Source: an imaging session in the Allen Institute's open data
# A motor cortex neuron that preferred the pauses

A mouse was offered water for activating one neuron in its motor cortex. The neuron was poorly suited to the job. It burst more than twice as often when there was no task, and within the task it favoured the pause after drinking. At first this hardly mattered, because the apparatus also paid out for noise. As the free rewards dried up, the success rate fell from 94% to 50%. Later the neuron's burst rate during trials doubled, but success recovered only to 57%.

The cells around it were occupied with something else. Four groups took turns as the mouse waited, licked for water, drank and finished drinking. Two of them divided a single, continuous bout of licking between them, changing over within half a second of the water's arrival.

## The circuit and the experiment

Layer 2/3 of motor cortex is a network of interconnected excitatory and inhibitory neurons. It receives sensory and frontal input and drives the deeper neurons that carry commands to the brainstem and spinal cord. A brain–computer interface tests how finely an animal can steer this network, because the experimenter decides which cell counts. Using the same task, Daie and colleagues (2026, bioRxiv preprint) deliberately chose active cells that responded weakly at trial start. Their mice typically raised the activity of this "conditioned neuron" within tens of trials, while most other cells changed little.

Here, 507 excitatory neurons were imaged 150 µm deep in primary motor cortex of a head-fixed, 15-week-old female mouse, in a field about 0.8 mm wide. They expressed GCaMP6s, which brightens when a cell fires. A "burst" below means a sharp brightening well above noise, probably several spikes.

Each trial began with a water spout withdrawing and a tone sounding. Whenever the conditioned neuron's brightness exceeded a threshold, the spout stepped closer, and brighter signals moved it faster. If it completed 13 steps within 10 seconds, the next lick released water. The mouse did 145 trials in 26 minutes and was rewarded on 94. The same cells were imaged at rest, with no task, for about five minutes before and three minutes after.

Two settings changed along the way. Around trial 37 the spout was made 40% less sensitive to the neuron. At trial 71 the drop was enlarged, by holding the valve open 20% longer. All measurements below come from this one session in one mouse.

## Early on, a silent neuron earned almost as much as an active one

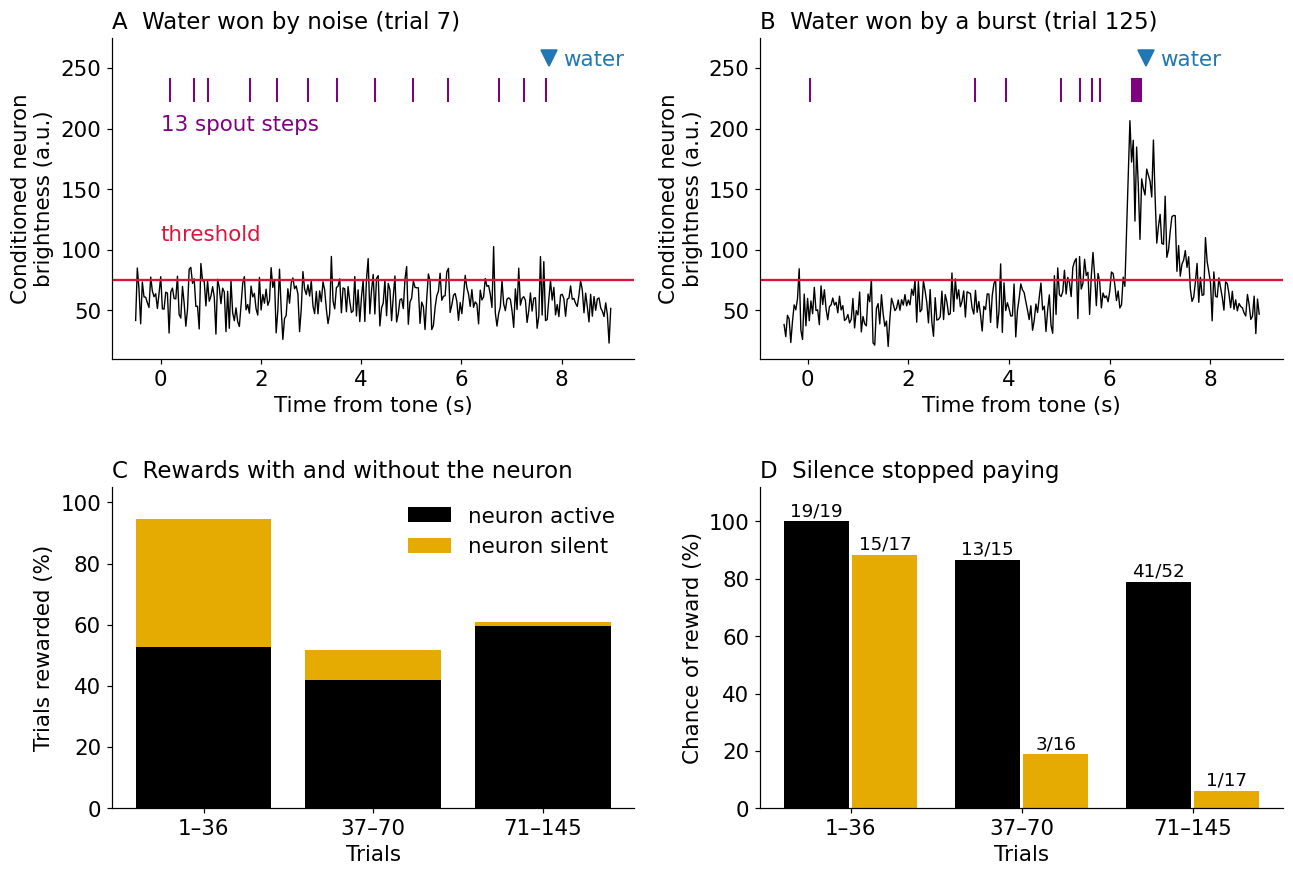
*Panels C and D leave out nine trials in which imaging was interrupted.*

The threshold lay so near the neuron's baseline that random flicker in the measurement crossed it, a problem the experimenter noted on the day. Such crossings typically lasted one image frame, a thirtieth of a second, whereas a real burst was still half as bright after about three-quarters of a second. Flicker nonetheless crept the spout forward (panel A). Across the 136 trials with unbroken imaging, 52% of spout steps came while the neuron showed no detectable activity.

In the first 36 trials, the mouse was rewarded on all 19 trials in which the neuron was active, and on 15 of the 17 in which it was silent. Activity mainly bought speed: over the session, trials won with the neuron took a median of 4.6 seconds, against 7.7 seconds for those won by noise.

Then silence stopped paying (panel D). Sensitivity was cut, and the baseline signal drifted down, halving the share of quiet frames that crossed threshold from 12% to 6%. Silent trials succeeded 3 times in 16 during trials 37–70, and once in 17 afterwards. Active trials still succeeded 41 times in 52 in that last stretch.

The early 94% success rate therefore reflects little skill. Learning from reward requires that outcomes differ according to what the cell does, and for the first six minutes they differed mainly in speed.

## Four groups of cells take turns through each trial

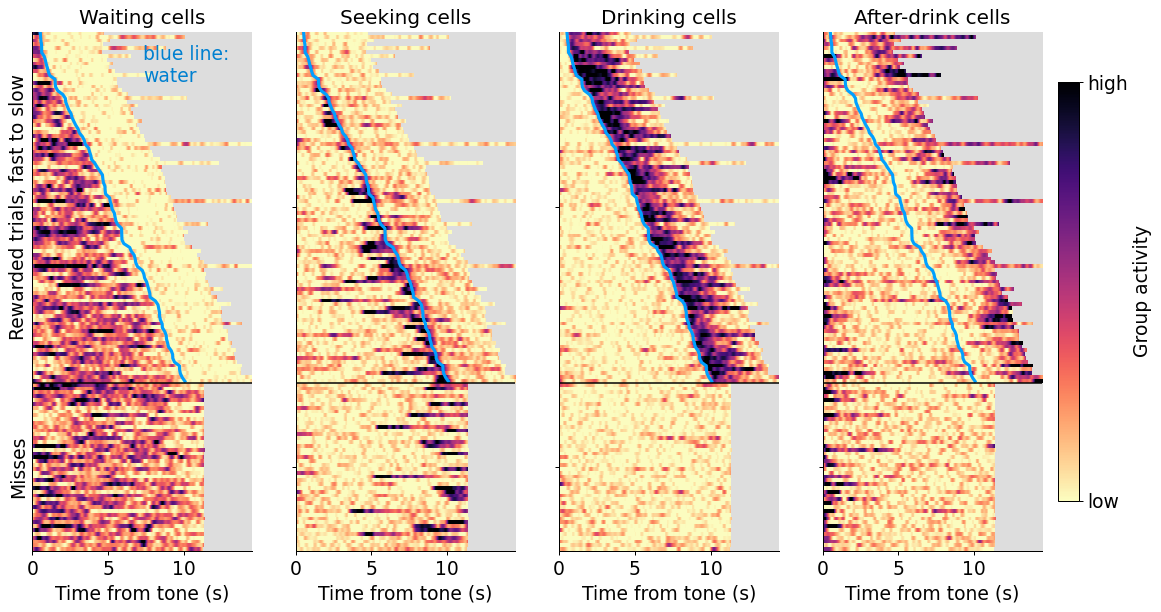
*Each row is one trial, and grey marks time after the next trial has begun. Cells were assigned to groups using trials other than the one displayed.*

Two-thirds of the neurons (341 of 507) changed their activity with the stage of the trial, many of them only faintly. A core of 156 cells clearly preferred one stage over all the others.

**Waiting cells** (41) switched on as the trial began and stayed active until the mouse started to lick, when their activity fell by more than 90%. On missed trials they could keep going for the full 10 seconds. As a group they did not track progress, being about equally active whether the spout had taken one step or ten.

**Seeking cells** (53) fired when the mouse licked at a spout that had come close but not yet delivered. They began a few tenths of a second before the tongue first touched it.

**Drinking cells** (28) fired when water arrived and faded over about three seconds. They stayed nearly silent on missed trials.

**After-drink cells** (34) built up as licking ended, peaked around the start of the next trial, usually about four seconds after the water, and then subsided.

These preferences were dependable. Of the cells assigned on half the trials, 97% preferred the same stage in the other half, and the assignments survived stronger removal of the background glow from surrounding tissue. General arousal alone could not produce four groups with different timing.

Trials lasted from half a second to ten, and the sequence stretched to fit. Each handover was tied to something the mouse did or received. The likely mechanism is that each stage brings its own movements and sensory input, which recruit a different set of cells, perhaps while local inhibition silences the previous set. Waiting cells might, for instance, reflect a posture or effort that the mouse holds until it can lick. Body movements were not measured, and licks registered only when they touched the spout.

The after-drink cells resemble neurons described by Daie and colleagues, which are active from reward until the next trial. Learning-related changes in connectivity were concentrated in those neurons, whose activity the authors interpret as preparatory. Here, the group was four times as active in the second before a trial if the previous trial had been rewarded than if it had been missed, although the pause after a miss was also much shorter.

This was more than a fading echo of the drink. Ten pauses stretched to 6–14 seconds because the apparatus waited for the conditioned neuron's signal to stay below threshold. The group remained active until the tone, and then fell to about a quarter of that level. Its activity did not, however, predict an early burst of the conditioned neuron (correlation −0.07). These cells seem to mark the state between a drink and the next trial, and whether they prepare anything remains open.

## One lick bout, two populations

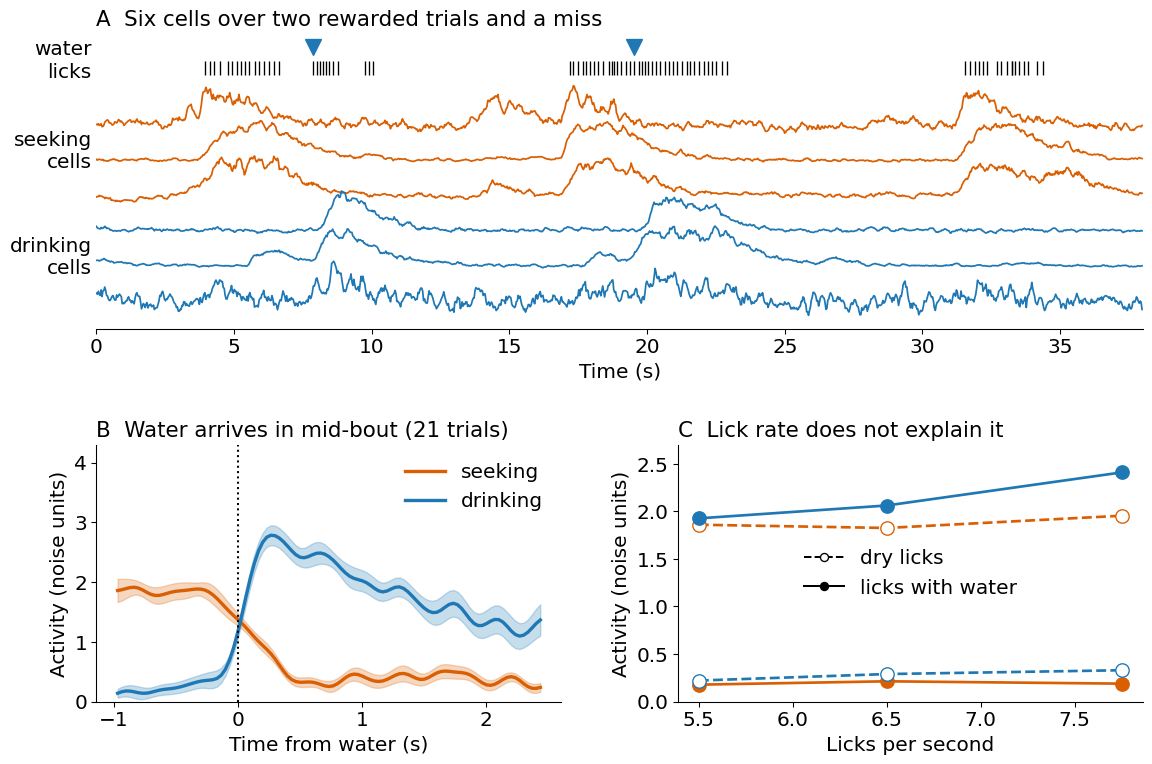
*Panel A shows fluorescence from strong example cells. In B and C, activity is corrected for the indicator's slow decay and expressed relative to each cell's noise. Smoothing makes both changes in B appear to start slightly early.*

Because noise often brought the spout in slowly, the mouse could touch it well before it would deliver. This separated licking from drinking. The tongue kept a similar rhythm in both, about 6.3 licks per second when dry and 6.8 with water, yet different neurons accompanied it.

Seeking cells were about nine times as active during dry licking as during drinking. Drinking cells were nearly eight times as active during drinking as during dry licking. The separation held at matched lick rates (panel C). Simply asking which group was more active identified 126 of 127 licking episodes correctly, using cells chosen on other trials.

On 21 trials the water arrived when the mouse had already been licking for at least 0.7 seconds (panel B). Drinking cells rose within about 0.2 seconds. Seeking cells lost four-fifths of their activity within half a second, although licking continued.

Motor cortex is known to carry more than a lick rhythm. Its tongue and jaw region encodes lick direction in mice (Mayrhofer and colleagues, 2019, Neuron), and some motor cortical neurons in monkeys fire more when a trial goes unrewarded (Ramkumar and colleagues, 2016, PLoS One). Seeking cells probably do not just signal an empty spout. When the mouse resumed licking the nearby spout after its drink, they reached only about a fifth of their usual level, although the drop was presumably gone by then. Yet they were still strongly active when the spout was a single step short of delivering.

My guess is that seeking cells accompany aimed reaches of the tongue, and drinking cells accompany lapping, swallowing or the feel of water. Expectation of water would fit the seeking cells equally well. The last step and the water typically came within a tenth of a second of each other, so this session cannot separate the two.

## Drinking cells did not distinguish earned water from lucky water

The noisy threshold supplied a natural experiment, since some rewards followed real activity in the conditioned neuron and others did not. A circuit that credited its own activity might respond differently to the two.

Drinking cells did not. In the first 70 trials, their response to 18 noise-won rewards was 1.04 times their response to 32 neuron-won rewards (95% interval 0.90–1.21). The pattern across the whole population did differ slightly during the drink (p about 0.001), through small differences spread over many cells. That need not be a signal of credit, because the mouse reached the two kinds of reward differently. Noise-driven approaches were slower, with more dry licking, and allowing for this weakened the difference without removing it (p about 0.02).

Single movements of the spout left no detectable mark. No cell responded reliably to 302 isolated, noise-driven steps that occurred at least a second away from any licking. By a similar measure, the spout's withdrawal and the tone at trial start excited about 40 cells.

This patch of cortex thus registered the start of a trial and its payoff strongly, and the small increments of feedback weakly if at all. If reward strengthens the inputs to recently active cells, as many learning theories propose, lucky water would reinforce whatever happened to precede it. That is a plausible reason for slow learning here. Signals too small for calcium imaging, or located in other layers or in dopamine axons, would have been missed.

## The conditioned neuron was most active with no task at all

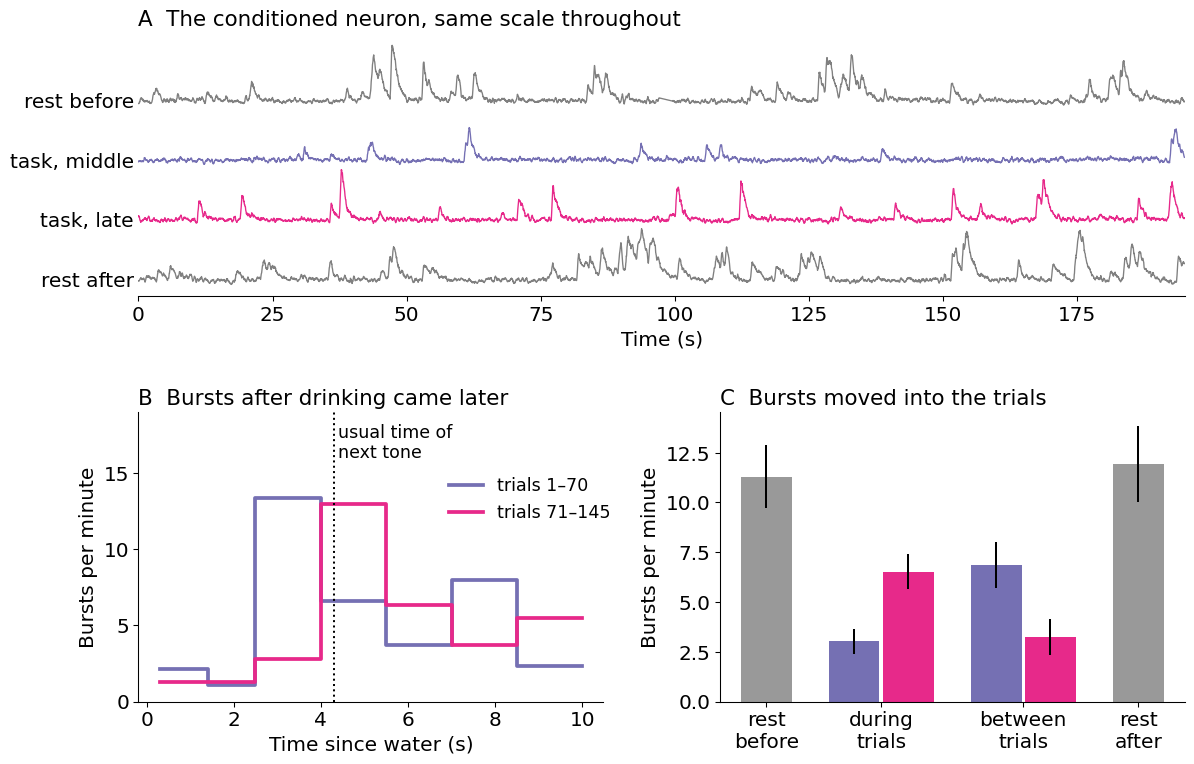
*Purple is trials 1–70 and pink is trials 71–145. Bursts are counted when they begin. Error bars show counting uncertainty.*

The conditioned neuron burst 11.3 times per minute at rest before the task, 5.0 times per minute during it, and 11.9 times per minute afterwards. Its bursts were about the same size in all three periods, so a shift of focus is an unlikely explanation. The neuron was presumably chosen partly for being active at rest, but that choice cannot explain its return to the same rate half an hour later.

This preference was uncommon. Among 155 cells that burst at least once a minute in the task or at rest, only 15 were more than twice as active in both rest periods as in the task. Sixty-three showed the opposite pattern.

Within the task, the neuron belonged to the after-drink group. It rarely burst during licking. In the first 70 trials it burst 13.3 times per minute between 2.5 and 4 seconds after water, against 3.0 per minute during trials. Bursts early in the pause postponed the next trial. Later ones could pay, because the cell was still glowing when the tone sounded. Over the session, 22 trials began within a second of a burst, and 21 were rewarded, in a median of 1.1 seconds against 5.9 for other wins.

One explanation would cover both preferences. The cell may be held down while the mouse is engaged with the spout, and released when that engagement ends. Alternatively, it may accompany some movement that the mouse makes mostly when idle. In either case, the task asked for activity in a state in which this cell tended to be quiet.

## Its bursts moved into the trials, perhaps helped by a longer drink

From trial 71 onward, the neuron's burst rate during trials was 6.5 per minute, up from 3.0 (p < 0.01 against shuffled trial order). Between trials it fell from 6.8 to 3.2. Its overall rate changed much less, from 4.6 to 5.5, so the change was mainly one of timing. The largest gain came in the first 2.5 seconds after the tone, from 2.3 to 9.8 bursts per minute.

The practical gain was less than a doubling. Including the last second before the tone, when bursts also paid, the rate rose from 4.2 to 6.3 per minute (p about 0.08), and it had already been 5.5 in the first 36 trials.

The increase was fairly selective. The typical active cell kept its rate during trials, and the conditioned neuron's gain ranked 21st of 507. This resembles the sparse changes reported by Daie and colleagues.

Part of it, however, may have required no learning. With the larger drop, the mouse's drinking bouts tended to last longer, a median of 2.8 seconds instead of 2.1 (p = 0.06). The neuron's after-drink peak moved from 2.5–4 seconds after water to 4–5.5 seconds (panel B). The next tone usually came at 4.3 seconds, and was delayed less often late in the session. Bursts that once began in the pause now began inside the next trial. Over the whole span from 2.5 to 8 seconds after water, the rate hardly changed (8.0 against 7.1 per minute).

A longer drink does not explain everything. More than eight seconds after any water, the rate also rose, from 3.2 to 5.7 per minute. On trials following a miss, with no drink to rebound from, it rose from 3.8 to 8.1. These overlapping comparisons rest on a few dozen bursts and are only moderately secure (p about 0.03 and 0.05).

That remainder could be learning, prompted by the loss of free rewards. It could also be a drift toward a more restful state as thirst eased, because cells that preferred rest tended, weakly, to gain activity late in the task (correlation 0.2–0.3). The evidence supports more activity during trials, but does not establish that the mouse gained deliberate control. Even late in the session, the neuron burst during trials at little more than half its resting rate.

## At rest the groups dissolve

If the four groups were tightly wired assemblies, their members should tend to fire together spontaneously. They scarcely did. Correlations between members of a group averaged 0.13–0.19 during the task, whose stages defined the groups, and at most 0.05 at rest. Seeking cells showed this most clearly, falling from 0.15 to about 0.01. The weakening held among members that kept bursting at rest.

Rest had an organisation of its own. The pattern of which pairs fired together was more alike between the two rest periods (similarity 0.28, where 1 is identical) than between either one and the intervening task (0.07–0.10), although small shifts of focus could contribute. The conditioned neuron changed company too. Its ten closest partners in the first rest period correlated with it at about 0.2 in the second, but at only 0.06 during the task.

Nor were the groups detectably clustered. Near neighbours, recognised roughly by their shared background light, belonged to the same group in 25% of pairs, against 26% for other pairs. The simplest reading is that the cells are intermingled, and that shared input tied to behaviour is what binds each group.

Finally, the third of cells with no detectable relation to the trial were mostly quiet throughout, which itself makes a preference hard to detect. They averaged about 0.4 bursts per minute in the task and 0.5–0.6 at rest, against 1.9 in the task for the other cells. Only 21 of these 166 burst as often as once a minute at rest. Activity was concentrated in a minority, with a tenth of all cells producing 57% of the bursts during the task.

## What the session suggests

In this patch of layer 2/3, which cells fired depended strongly on what the mouse was doing, down to the difference between licking for water and lapping it. The conditioned neuron came to the task with its own place in that cycle, just after the drink and just before the trial, where a second or so decided whether a burst delayed the next trial or won it. It is a guess, but a testable one, that part of rapid brain–computer interface learning consists of rescheduling activity a cell already has, although rescheduling cannot explain this neuron's gain after misses. Varying the pause between trials while keeping the drop size fixed would show whether the bursts follow the tone or the end of the drink.

